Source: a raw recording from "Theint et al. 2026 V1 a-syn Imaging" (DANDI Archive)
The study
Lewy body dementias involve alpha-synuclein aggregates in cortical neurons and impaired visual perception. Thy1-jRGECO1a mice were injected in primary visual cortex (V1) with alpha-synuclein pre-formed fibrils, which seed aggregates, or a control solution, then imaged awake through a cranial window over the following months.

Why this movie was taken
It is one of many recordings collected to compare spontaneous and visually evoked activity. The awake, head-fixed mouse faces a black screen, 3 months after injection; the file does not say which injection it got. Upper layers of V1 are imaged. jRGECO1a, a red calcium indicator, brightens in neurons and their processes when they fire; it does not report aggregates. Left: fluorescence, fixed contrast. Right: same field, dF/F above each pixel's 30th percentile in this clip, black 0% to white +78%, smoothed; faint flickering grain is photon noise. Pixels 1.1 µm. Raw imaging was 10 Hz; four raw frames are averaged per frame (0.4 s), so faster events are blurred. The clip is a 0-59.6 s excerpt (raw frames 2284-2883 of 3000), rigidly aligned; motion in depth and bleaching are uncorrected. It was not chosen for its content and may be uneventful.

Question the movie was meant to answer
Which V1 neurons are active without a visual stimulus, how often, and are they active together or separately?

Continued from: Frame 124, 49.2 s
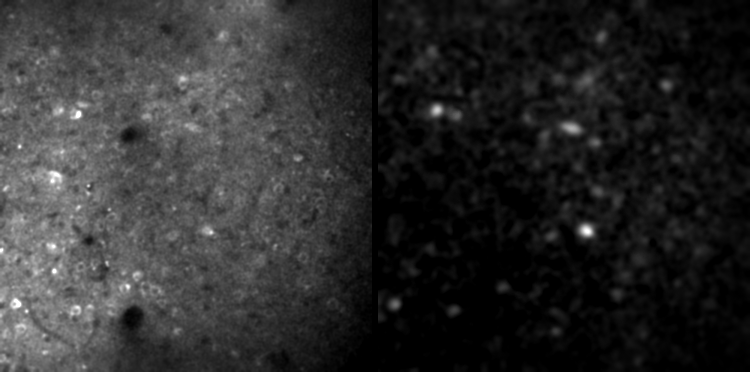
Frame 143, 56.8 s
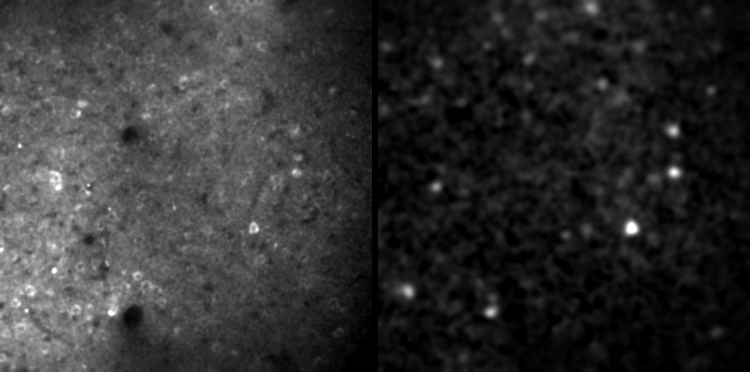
V1 passes through a field-wide surge and a stretch of sparse firing into a second surge that reshuffles its members. At 49.6 s neuropil lifts everywhere and about a dozen cells are up, including the right-hand cell of the touching pair, which stays strong to 50.4 s. Neuropil is nearly dark at 51.6 s, yet the neuron left of the upper vessel is strong from 51.2 to 53.2 s, again without a local surge. At 54.4 s the central neuron that dominated at 49.2 s bursts again alongside a neighbour, while the upper half stays quiet.

At 55.2 s neuropil jumps, most in the lower left, and nearly twenty scattered cells are up; a depth shift at this step may have revealed some of them. By 55.6 s the right-hand cell of the pair responds strongly too. Neuropil drops at 56.0 s and partly recovers by 56.8 s, when that cell is near baseline with its ring intact, consistent with a finished burst. One right-side neuron is strong at 55.6, 56.4 and 56.8 s, while most others are replaced. The brightest neuron now shows a newly crisp, roughly triangular outline, suggesting a pyramidal cell.

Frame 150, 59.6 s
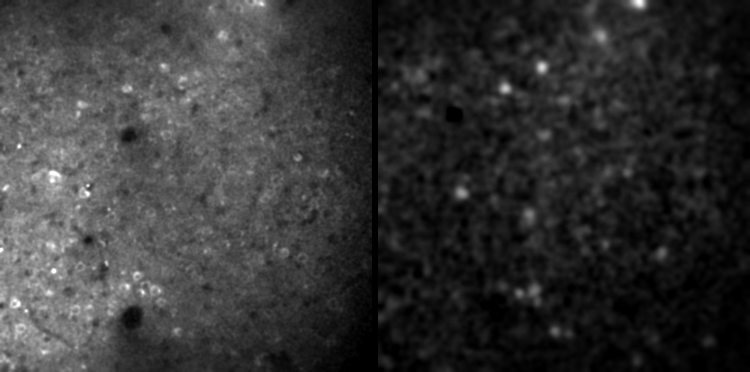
V1 ends the clip as it began, with small, changing groups of neurons firing while the shared background rises and falls. By 57.2 s the neuropil has collapsed and the triangular neuron has dimmed; it is almost gone at 57.6 s, consistent with calcium clearance after a burst. Meanwhile a right-of-centre neuron starts rising at 57.2 s and dominates at 57.6 s over nearly silent neuropil, another clear case of firing without a local surge.

Neuropil then builds to a field-wide lift at 58.4 s, collapses at 58.8 s as a neuron left of the large lower vessel, already rising, reaches its peak, and returns at 59.2 s. The tissue structure in view hardly changes across these reversals, and the indicator in Thy1 lines decays by half in 110–180 ms (PMC6181368), so they are probably real fluctuations of shared activity.

By 59.6 s an upper-middle neuron persists, the neuron above the upper vessel joins and a top-edge cell is strong. The neuron left of that vessel does not join. Across the clip more cells are active when the neuropil is up, so firing looks loosely coordinated, with a changing membership.

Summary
In this patch of upper-layer V1, neurons fire sparsely while the animal sees only a black screen. Spikes admit calcium, jRGECO1a brightens, and clearance dims it again, by half in about 110–180 ms in published Thy1-jRGECO1a lines (PMC6181368). Individual cells burst on top of a neuropil signal that pools many axons and dendrites and probably tracks shared excitation or arousal.

A regional rise came at 2.8 s, and broader ones at 10.4, 11.6–13.2, 14.8, 20.8, 22.8, 25.2, 41.2, 42.0, 49.6 and 55.2 s, among others, each with a partly different set of cells. Near-silent lulls separated many of them, including 8.8, 10.8, 14.4, 17.2, 24.0, 33.2 and 39.2 s. Single cells also fired over quiet neuropil, most clearly at 17.2 and 57.6 s. No lasting trend appeared.

Field fluorescence swung from 19% below to 15% above its mean, often within 0.4 s. Small constant puncta did not follow these swings, which argues against changing illumination or focus as their main cause. Neuropil in mouse V1 is known to fluctuate coherently over at least 200 µm (PMC5519560). Depth shifts did occur, for example at 14.8, 20.4 and 22.4 s, and probably account for some cell turnover.

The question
The movie answers this partly. Typically about six cell-sized sites stood clearly above their surroundings in a frame, from none at 8.8 and 24.0 s to about two dozen at 2.8 s. About half of the sites that were ever active did so only once or twice in the minute. The most frequent, the neuron left of the upper vessel, was up in about a third of frames.

Cells are neither independent nor locked together. The active count varied nearly three times more than expected if sites fired independently, and rose with the neuropil, with near-joint onsets at 2.8, 22.8 and 55.2 s. Within and between these events membership changed and onsets were staggered. Spike rates and fine synchrony remain unresolved because frames average 0.4 s and focus shifts can mimic some onsets. One clip of unknown injection cannot show an effect of synuclein.

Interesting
1. The touching neurons above the large lower vessel alternate (12.0–12.8 and 39.6–41.2 s). They were clearly active together in at most one frame, where about four would be expected by chance. They may receive different inputs or inhibit each other indirectly. Confidence is low to moderate, because the pair was picked after seeing it and one cell's signal partly follows the focal plane. Test: correlate their traces over all recordings at 10 Hz, against shuffled pairs.

2. The neuron left of the upper vessel is frequently re-recruited, often over weak neuropil (17.2, 34.0–36.8, 51.2–53.2 s), and may be unusually excitable or tied to movement. At 59.6 s its spot lies below baseline with much of its ring missing, so it may have left focus and some of its silences are uncertain. Confidence is moderate. Test: volumetric imaging with pupil and running records.

3. Several small spots and a left-hand soma cluster stay bright throughout with little dF/F. Spots could be lysosomal jRGECO1a, reported in V1 neurons (PMC4846379) and in Thy1-jRGECO1a mice (PMC6181368), or lipofuscin; the somata could have high resting calcium. Confidence in the cause is low. Test: spectral imaging, lysosome staining, and synuclein histology of the same cells.

